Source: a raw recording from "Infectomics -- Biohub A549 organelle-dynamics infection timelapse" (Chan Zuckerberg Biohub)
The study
The archive collects live 3D timelapses of A549 human lung adenocarcinoma cells carrying fluorescent organelle reporters, uninfected or infected with Zika or dengue virus, imaged on Mantis, a combined label-free and light-sheet fluorescence microscope. This experiment has uninfected control fields and dengue fields.

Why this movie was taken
It is one of 8 dengue fields (MOI 5; wells B2 and C2), this one from well B2; 8 uninfected fields (wells B1, B3) are the comparison. It was not chosen for what it shows and may be uneventful. Top: fluorescence, green = SEC61B (endoplasmic reticulum). A viral sensor (magenta) is listed, but this well shows only background there, so its cells appear to lack it; no channel reports which cells are infected. Bottom: label-free phase, same field, one plane. 125 frames, 10 min apart, 4 to 24.67 h after infection (taking the archive's 'hours post perturbation' as the first frame); 0.189 µm per pixel. Fluorescence is a projection that may not span the cells' depth, at gamma 0.7 and fixed contrast; the brightest parts can saturate. Bleaching, drift and focus are uncorrected. Fields of one well can overlap.

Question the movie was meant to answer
Do the ER signal and the cells' shape, number and behaviour change over these hours after dengue virus was added, and if so, how and when?

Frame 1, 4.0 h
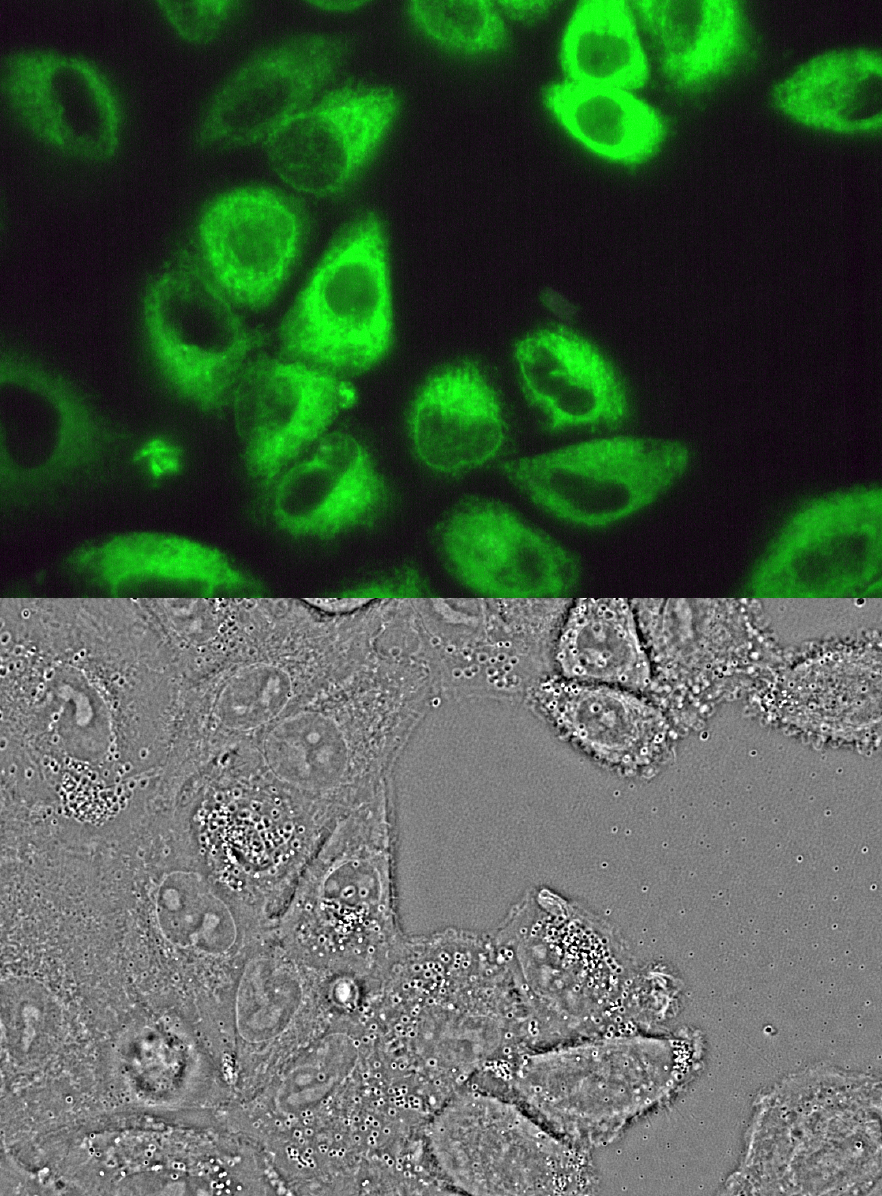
These are A549 lung epithelial cells, and the reporter marks SEC61B, a subunit of the channel that passes newly made proteins into the ER. The ER is one continuous membrane system, with sheets around the nucleus, tubules toward the periphery, and the nuclear envelope. Dengue depends on it: in other work, its polyprotein is made and inserted there, and the virus remodels ER membrane into replication vesicles and assembles new particles on it. The experiment asks whether that demand changes the ER or the cells' shape, number and behaviour.

At 4 h the ER looks ordinary. SEC61B is densest beside the nucleus, thins into a fine network outward, and outlines several nuclear envelopes. One nucleus is deeply folded, with envelope running into the groove; some cells pile their ER on one side. Brightness differs widely between neighbours, probably reflecting reporter expression and cell thickness rather than infection, which nothing here reports.

Most cells are spread and attached, with intact nuclei and clear nucleoli, in a partly confluent sheet bordering open substrate. Many hold clusters of refractile granules, probably lipid droplets or other vesicles. Two compact SEC61B-bright bodies, rounded in phase, are probably dying cells or fragments, too early to blame on virus.

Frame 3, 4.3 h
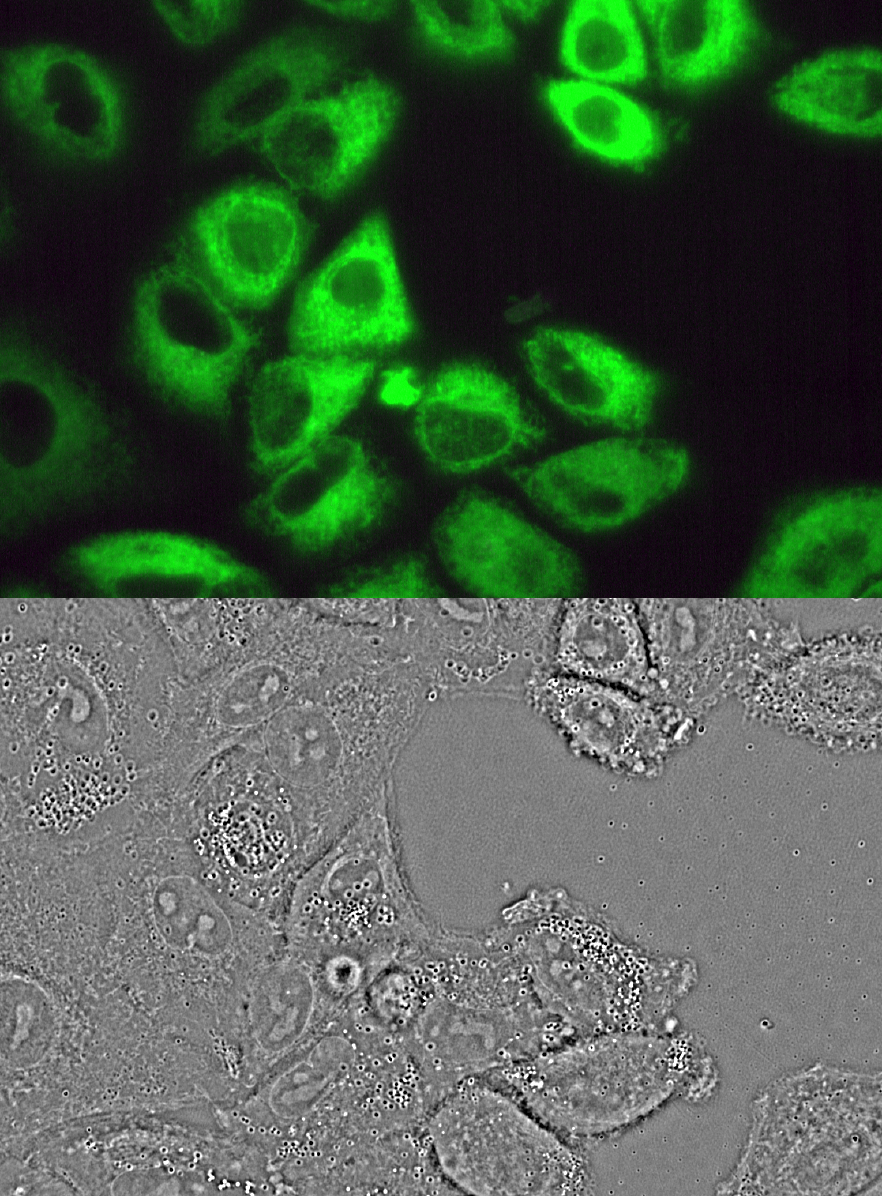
The attached cells keep an ordinary ER while crawling and ruffling at the free edge. The SEC61B network, nuclear envelopes and one-sided ER piles persist, with no new aggregates. The granule-rich cell with the folded nucleus and its lower neighbour reshape ruffled margins over open substrate, and the first cell's ER reaches further outward. This is probably actin-driven protrusion, with the ER following the cytoskeleton. The folded nucleus also changes outline as its cell elongates, as a deformable nucleus would under cytoskeletal force.

The granular, SEC61B-bright body at lower left stays nearby at 4.2 h, then is gone by 4.3 h, when a similar body lies among the central cells. It is probably the same loosely held dying cell or fragment carried across the sheet, since attached cells do not crawl tens of micrometres in ten minutes; a different one may have landed.

The other rounded body persists in phase but loses its SEC61B spot, so that signal may have belonged to an adhering fragment or left the imaged depth. No virus-specific response is evident.

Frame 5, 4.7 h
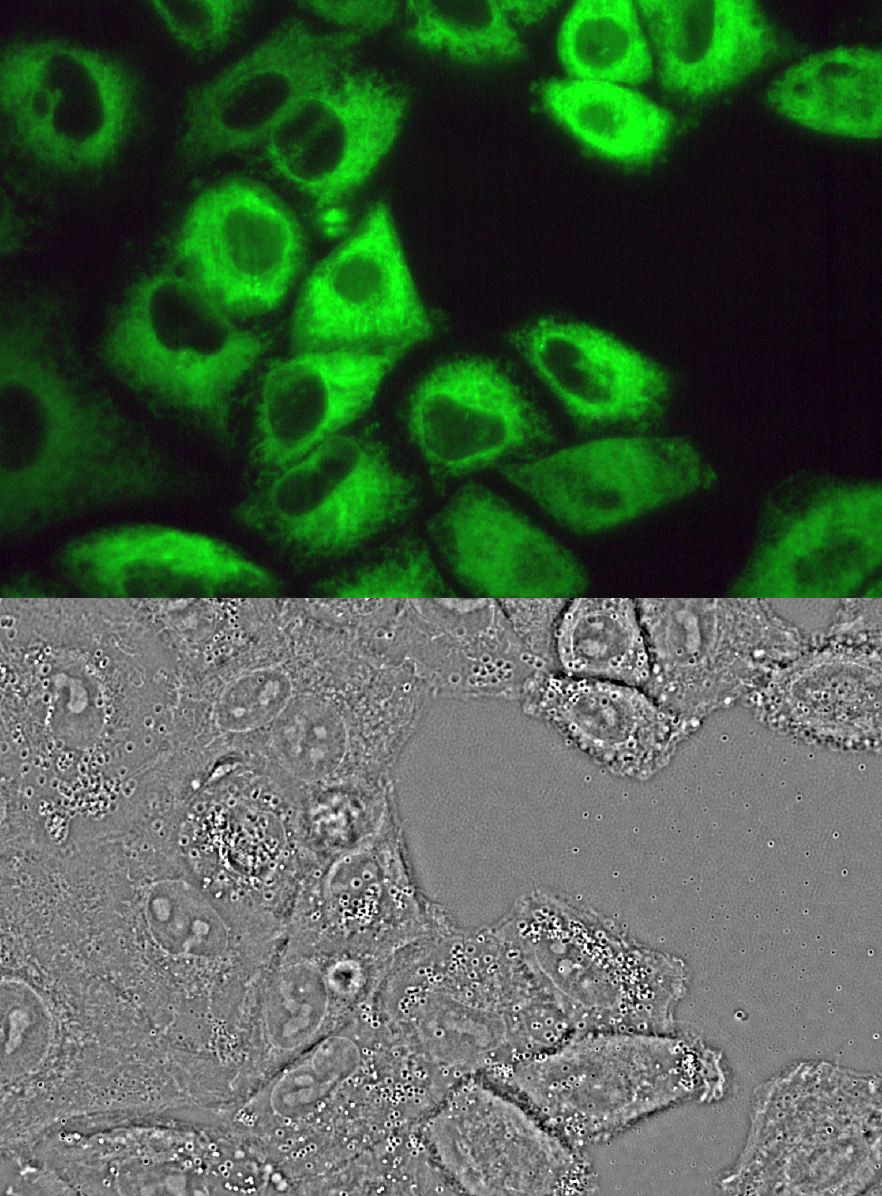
The free-edge cells keep remodelling their margins while their ER stays ordinary. The granule-rich cell gathers its ruffled lip into a narrow upright projection by 4.5 h. By 4.7 h it has withdrawn it and spread a smoother, broader margin, probably through fast actin turnover as failed protrusions fold back and new lamella attaches. Its lower neighbour keeps a ruffled tip, and SEC61B now tapers further toward it, as ER following an advancing edge would.

The granular body leaves its place among the central cells and, by 4.7 h, a similar one sits roughly 30 µm away, between the granule-ringed cell and the triangular cell, carrying only small SEC61B spots. This second jump strengthens the idea of a loosely held dying cell or fragment; the smooth rounded body beside its old site stays put.

More peripheral tubules and folds in several nuclear envelopes are visible, but a slight focus shift could reveal these. No cell divides or detaches, and nothing points to virus.

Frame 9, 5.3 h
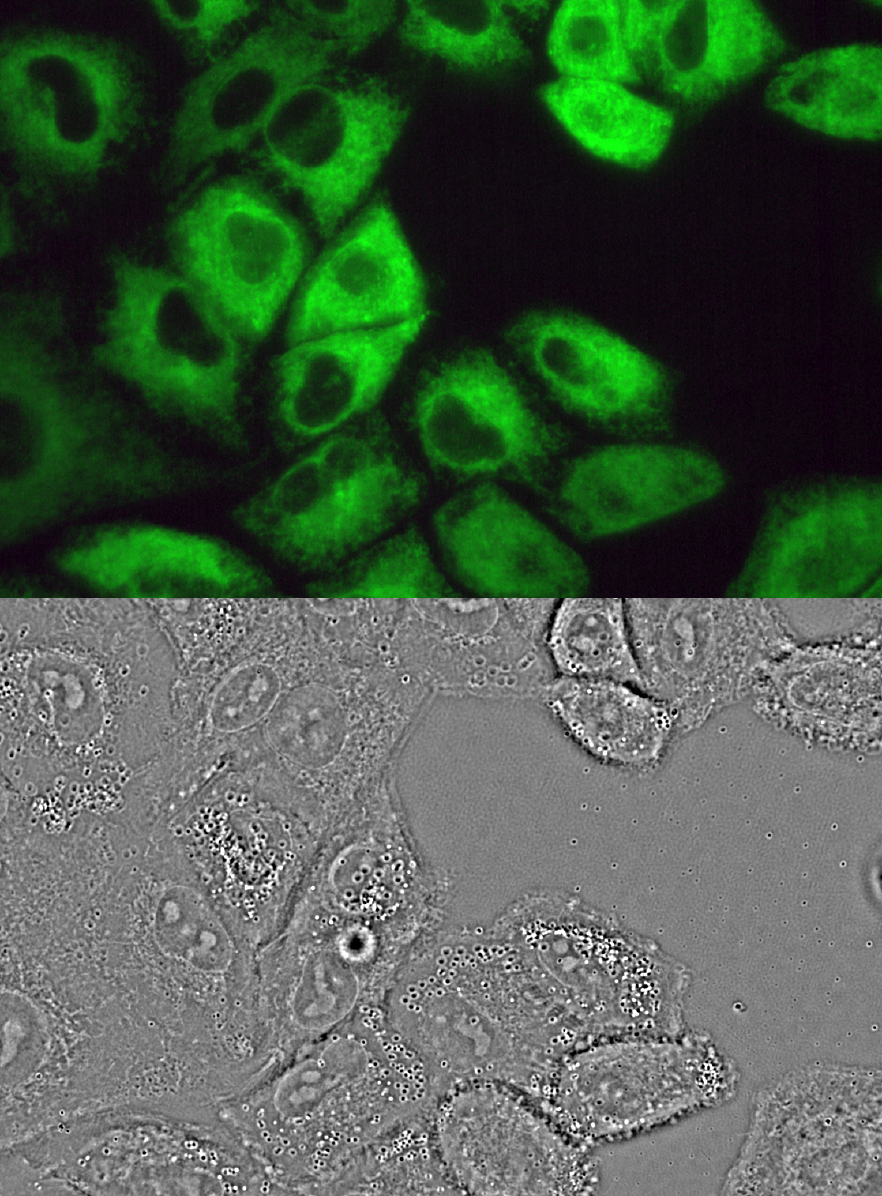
A loose cell, probably dead or dying, is passing through while the attached sheet keeps crawling with an ordinary ER. The granular body leaves its spot beside the triangular cell by 4.8 h. A similar rounded one then appears over open substrate, moves several cell widths by 5.0 h, and reaches the field's edge by 5.2 h. It is intensely SEC61B-bright with a ragged outline, as expected if ER is packed into a shrunken, blebbed cell. It may be the same body entering the imaged depth, or a second one. Smaller fragments also come and go.

The granule-rich cell's lower neighbour changes most. Its ER withdraws from the trailing end and its pointed front blunts into a broader ruffled edge, leaving a compact oval. This is probably tail release and contraction during crawling, though early rounding is possible.

In the lower central cell, SEC61B now outlines a deeply notched or two-lobed nucleus, which focus may simply have revealed. No attached cell divides or detaches, and no ER change points to virus.

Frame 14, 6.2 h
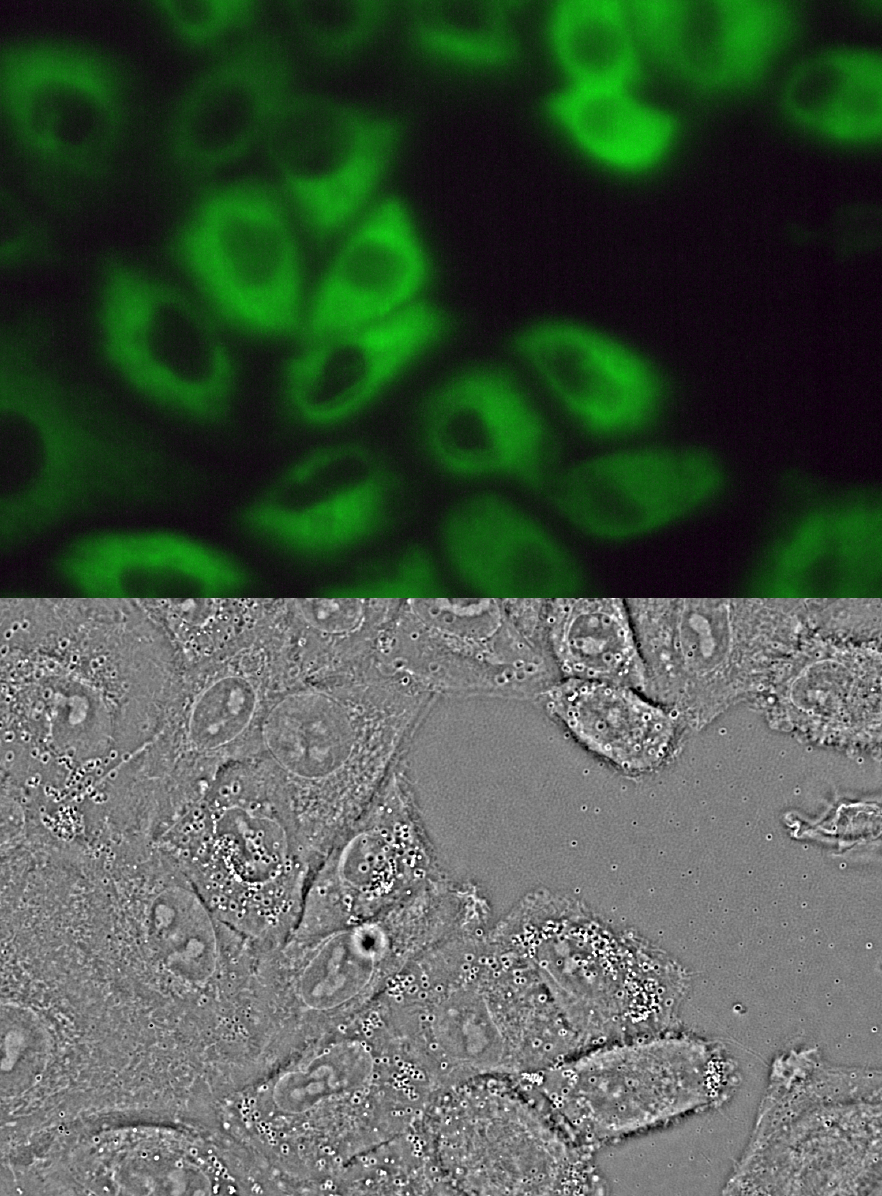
The attached cells keep extending and remodelling their edges while the ER stays ordinary. The cell beneath the triangular cell pushes a curled, ruffled tip into the gap from about 5.7 h, and its SEC61B-labelled ER stretches toward it, as expected if the cytoskeleton draws ER into an advancing protrusion. The cell at the lower right also raises a ruffled corner by 6.2 h. The granule-rich cell's lower neighbour remains a compact, attached oval, which weakens the suggestion of early rounding.

In the upper-left cell, the granule cluster loosens and spreads, probably by transport along microtubules. The lower central cell's two-lobed nuclear outline becomes elongated by 6.0 h, through deformation or a different imaged depth.

A wrinkled, weakly SEC61B-positive structure enters from the right at 5.8 h; it may be a neighbour's ruffling lamella or a collapsed loose cell. The network's disappearance at 6.2 h is defocus, so it gives no evidence of ER loss or a dengue response.

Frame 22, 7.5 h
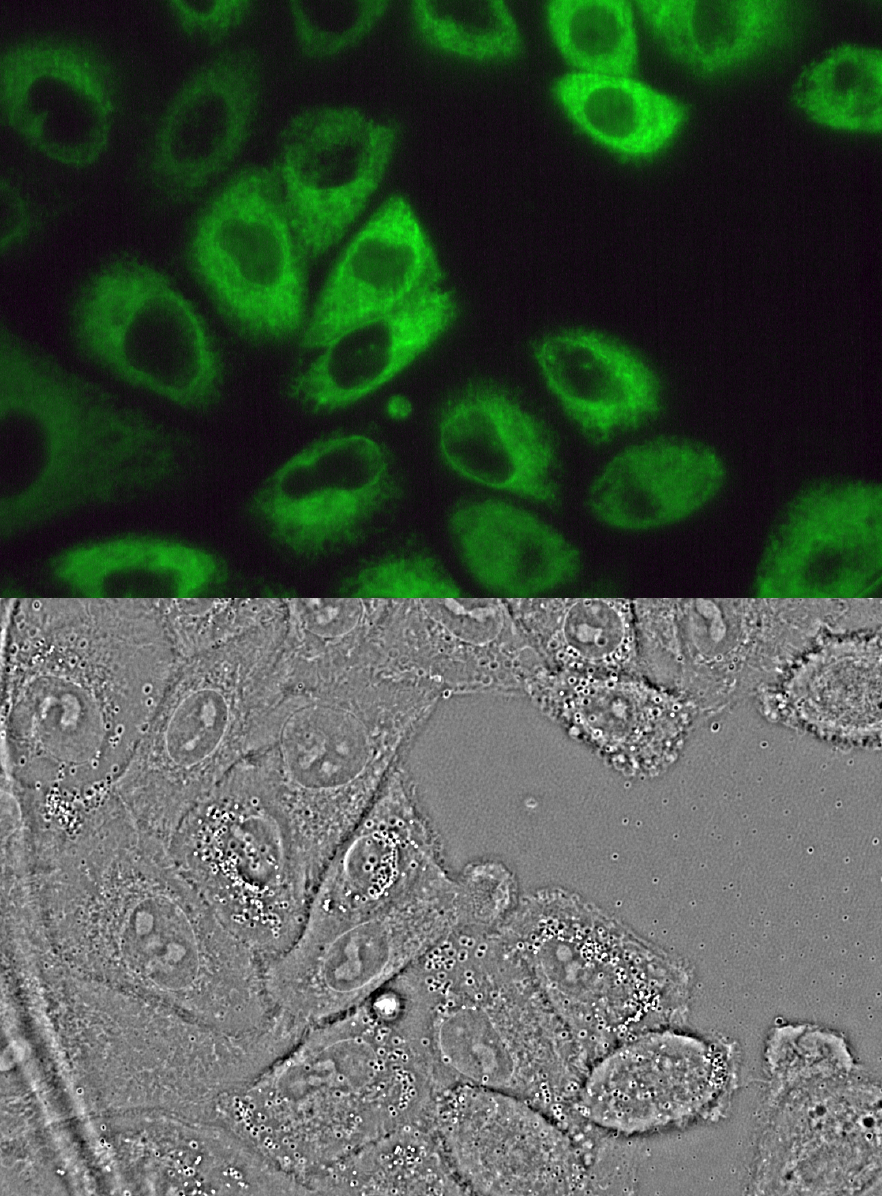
The attached cells keep an ordinary ER while loose material drifts over them. By 6.3 h the SEC61B network and nuclear envelopes are sharp again, confirming that their loss at 6.2 h was defocus. The lower central cell's two-lobed nuclear outline has returned, so its earlier elongation was probably partly a matter of imaged depth.

The cell beneath the triangular cell turns its curled tip into a rounded ruffle without visibly filling it with ER, and the lower-right cell broadens its raised corner into a lobe. Actin-driven membrane therefore probably advances ahead of the ER. The granule-rich cell's lower neighbour stays oval and attached.

A folded sheet lies across the central cells from 6.5 to 7.2 h, and the wrinkled structure leaves by 7.3 h, favouring loose debris over a neighbour's lamella; their faint signal could be SEC61B or autofluorescence. The smooth rounded body slips into the gap below and shows SEC61B again, probably having settled into the imaged depth. No division or dengue-specific response is evident.

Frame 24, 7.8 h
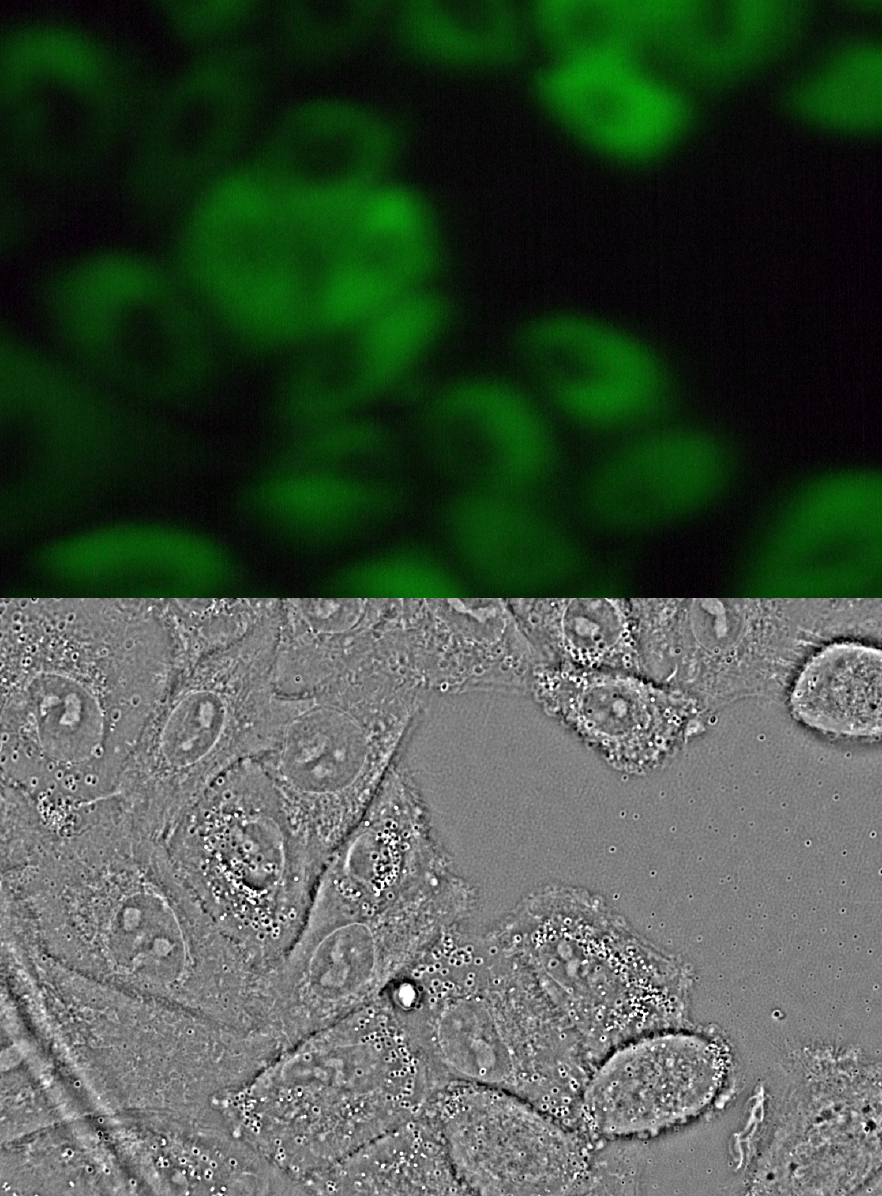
The cell at the upper right is pulling in its margin and rounding up. It still has a broad, ragged edge at 7.5 h, but by 7.8 h it is compact and smooth-rimmed, with fine strands reaching over the substrate it has left. These are probably retraction fibres, left where adhesions hold as cortical actomyosin contracts. Its nuclear void in SEC61B is less distinct at 7.7 h, so entry into mitosis is a good possibility, but no chromosomes are resolved; detachment or early death could look similar.

The other free-edge cells lose protrusions. The cell beneath the triangular cell resorbs its rounded ruffle by 7.7 h, leaving a low, smooth margin, and the lower-right cell loses its raised lobe. A thin wavy strand beside it at 7.8 h may be folded membrane or debris.

The SEC61B network is ordinary at 7.7 h; its blur at 7.8 h is defocus, since phase still shows intact nuclei and nucleoli. Nothing ties these shape changes to dengue.

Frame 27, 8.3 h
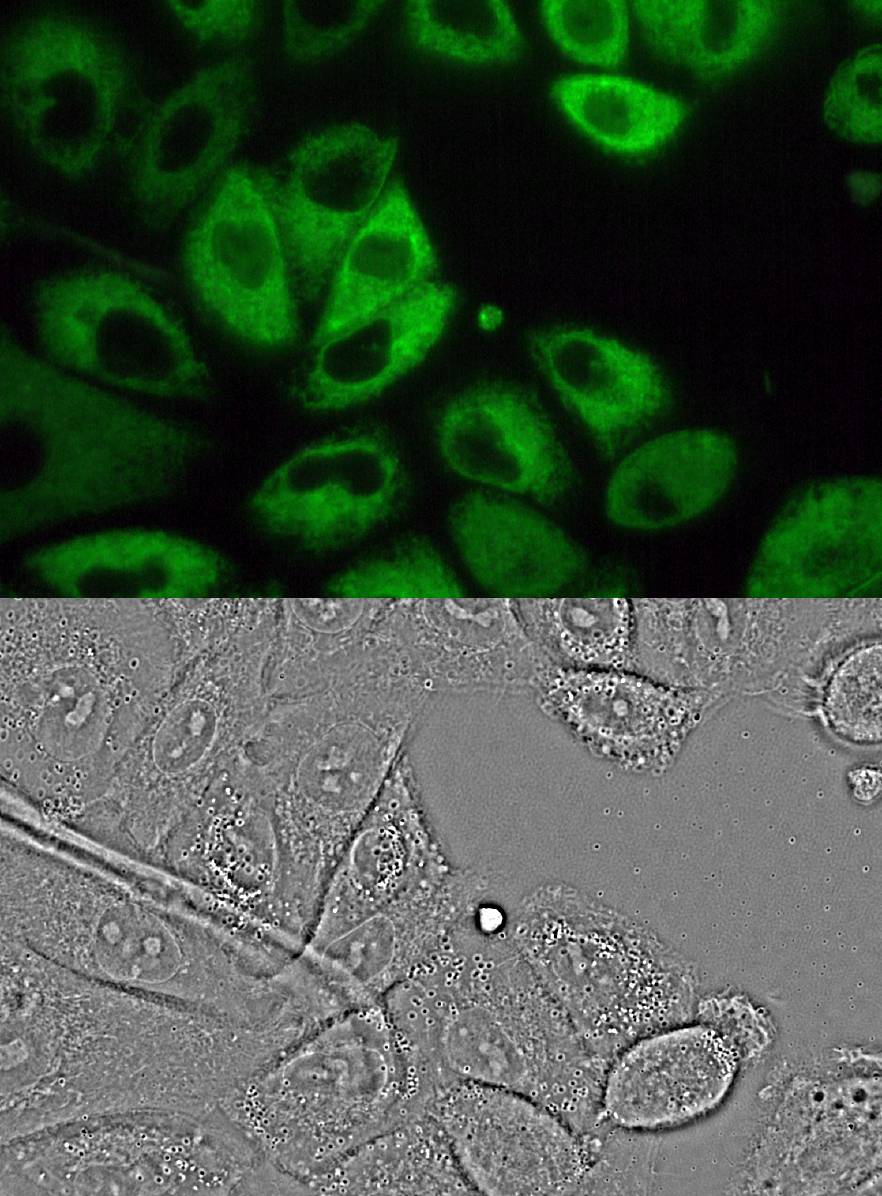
The attached cells keep making and withdrawing protrusions, with the ER following only partly. The cell beneath the triangular cell pushes out a curled ruffle at 8.2 h and loses it by 8.3 h. Its SEC61B tapers to a point toward the ruffle, then blunts, suggesting that ER can follow a protrusion and retreat within about ten minutes. The granule-rich cell's oval neighbour carries a ruffled flap by 8.3 h, while its SEC61B stays compact. That flap is probably a new actin-driven protrusion, and further argues against early rounding, although loose debris could contribute.

The upper-right cell remains rounded, with thicker fibres anchoring it. Mitosis remains possible, but no division is visible.

SEC61B is sharp again from 8.0 h, confirming defocus at 7.8 h. The lower central cell's two nuclear profiles join at 8.3 h, favouring one deeply notched nucleus seen at different depths. The smooth rounded body leaves its gap by 8.3 h, as expected if loosely held. No dengue-specific ER change is evident.

